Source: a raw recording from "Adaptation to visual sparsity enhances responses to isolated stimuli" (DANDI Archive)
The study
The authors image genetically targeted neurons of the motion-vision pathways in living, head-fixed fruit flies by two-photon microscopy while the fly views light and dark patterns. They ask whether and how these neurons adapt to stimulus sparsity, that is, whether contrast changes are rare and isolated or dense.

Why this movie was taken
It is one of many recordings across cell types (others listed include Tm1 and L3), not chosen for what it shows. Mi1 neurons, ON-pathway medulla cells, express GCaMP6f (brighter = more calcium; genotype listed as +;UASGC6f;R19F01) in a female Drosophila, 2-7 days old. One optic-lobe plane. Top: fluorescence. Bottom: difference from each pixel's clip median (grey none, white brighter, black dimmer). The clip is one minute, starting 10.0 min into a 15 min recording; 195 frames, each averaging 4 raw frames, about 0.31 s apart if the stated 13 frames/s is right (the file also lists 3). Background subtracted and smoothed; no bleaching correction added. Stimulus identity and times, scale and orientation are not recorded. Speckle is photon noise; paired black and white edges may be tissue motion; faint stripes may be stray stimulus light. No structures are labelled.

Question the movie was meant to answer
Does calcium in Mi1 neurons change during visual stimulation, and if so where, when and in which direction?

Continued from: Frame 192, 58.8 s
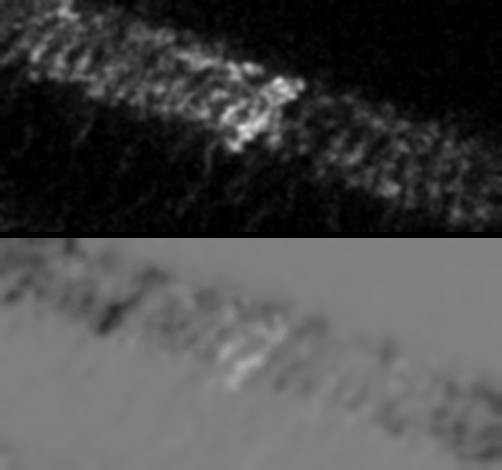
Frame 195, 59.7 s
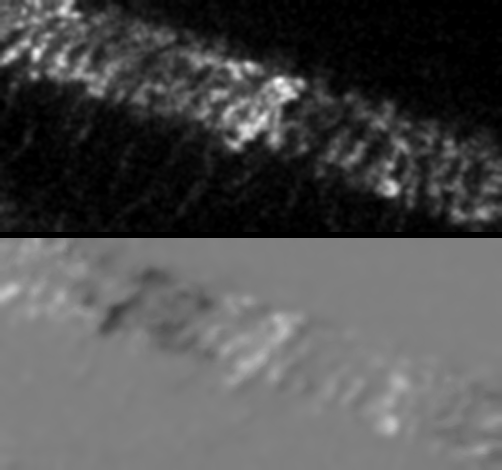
Mi1 columns at the process-bearing end and at the border regain calcium, while those between the end and the middle stay low. The process-bearing end rises by 59.1 s and is slightly above median by 59.4–59.7 s, so its dip at 58.8 s was brief and light had probably not left it for long. The border stays active throughout. The isolated spot near the far end brightens by 59.4 s and strengthens by 59.7 s with a second spot across the band, while the far end climbs from low to about its median.

Light probably relieved L1's inhibition on several separate patches. The intermediate columns recover only partly at 59.4 s and sink again to about a third below median, so a dark patch between lit ones fits better than one bright region passing through.

Over this minute, Mi1 calcium rose and fell repeatedly in local groups, with a few nearly sheet-wide silences and a long spell of raised calcium between the last two. Its median lies well above the deepest lows, but continuous stimulation could hold it there, so a resting tonic level is not shown. Without stimulus times, neither the visual cause nor adaptation to sparsity can be tested here.

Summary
Mi1 neurons repeat once per medulla column, so position along the imaged sheet corresponds to position in visual space. In other work, darkness makes L1 release glutamate, activating L1 lowers Mi1 calcium [PMC6079023], and light lifts this inhibition so that Mi1 calcium rises and T4 is driven. Here, groups of columns gained and lost GCaMP6f signal within a second, often in opposite directions. One half of the sheet, the brighter one with the more conspicuous fine processes, was low at 0 s while columns beyond the mid-sheet border were active. For 24 s calcium moved between groups, with deep lows in the process-bearing half at about 4.6–4.9, 8.0 and 12.3 s. From 24.3 to 26.2 s almost the whole sheet fell silent, that half by up to 88% and the rest by 50–70%, broken only by a brief far-end response. Recovery then spread from the end to the border by 27.7 s. From then until 56.3 s the process-bearing half stayed near or above its median, with about twice its earlier signal and much shallower swings, while columns beyond the border kept pulsing, most strongly just past it at 38.5 s. Most of the sheet went silent again at 57–58 s and recovered from the end inward, but at 59.7 s a low group remained between active ones. Patches of light and dark, or moving patterns, probably drove this.

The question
The movie answers it partly. Mi1 calcium clearly changes, in both directions and throughout the sheet, at many times in the minute. Opposite signs in neighbouring columns at 0.0, 12.0 and 59.7 s, the far-end gain with process-bearing columns low at 5.5 s, and recovery after silence at 26.5–27.7 and 58.5–58.8 s show this best. Bleaching, tissue movement or whole-sheet focus change cannot readily explain fast, reversible and opposite local changes. The lasting rise after 27 s is less secure, because the neurites reappeared slightly displaced and with a different pattern. A link to vision is plausible but unproven, because stimulus identity and times are missing and spontaneous or state-dependent activity is not excluded. Adaptation to sparsity cannot be judged.

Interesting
1. The process-bearing half switched from deep swings before 24 s to raised, shallow fluctuations from 27.7 to 56.3 s, with a sheet-wide silence at each end. That bracketing suggests a new stimulus period, perhaps denser or brighter; L1's sustained calcium falls as luminance rises, and Mi1 adapts strongly and almost instantly to contrast [PMC8967382]. I am fairly sure of the switch and unsure of its size, because the plane shifted during the first silence. Known stimulus times, a calcium-independent red marker and locomotion tracking would test it.

2. Median signal sits well above the deepest lows, so darkening can remove calcium from Mi1 and both contrast signs could be signalled. I am unsure that this is tonic rather than maintained by the stimulus: Mi1 neurons of another fly in this dataset sat near their floor between sheet-wide responses. Graded light steps from a steady grey, with voltage imaging, would test it. Removing GluClα from Mi1 alone would not suffice, since that spares its ON responses [PMC6845231]; L1 silencing or circuit-wide loss would be needed.

3. Recovery spread both middle-to-end and end-to-border, so its order is probably set by input rather than fixed wiring. In the first 24 s activity graded smoothly along the process-bearing half, yet a group just beyond the border was uncorrelated with it, as fixed patch edges might produce. I am moderately sure about the orders and unsure about motion. Faster imaging with mapped receptive fields and bars moving in opposite directions, compared with patches flashed in place, would separate them.

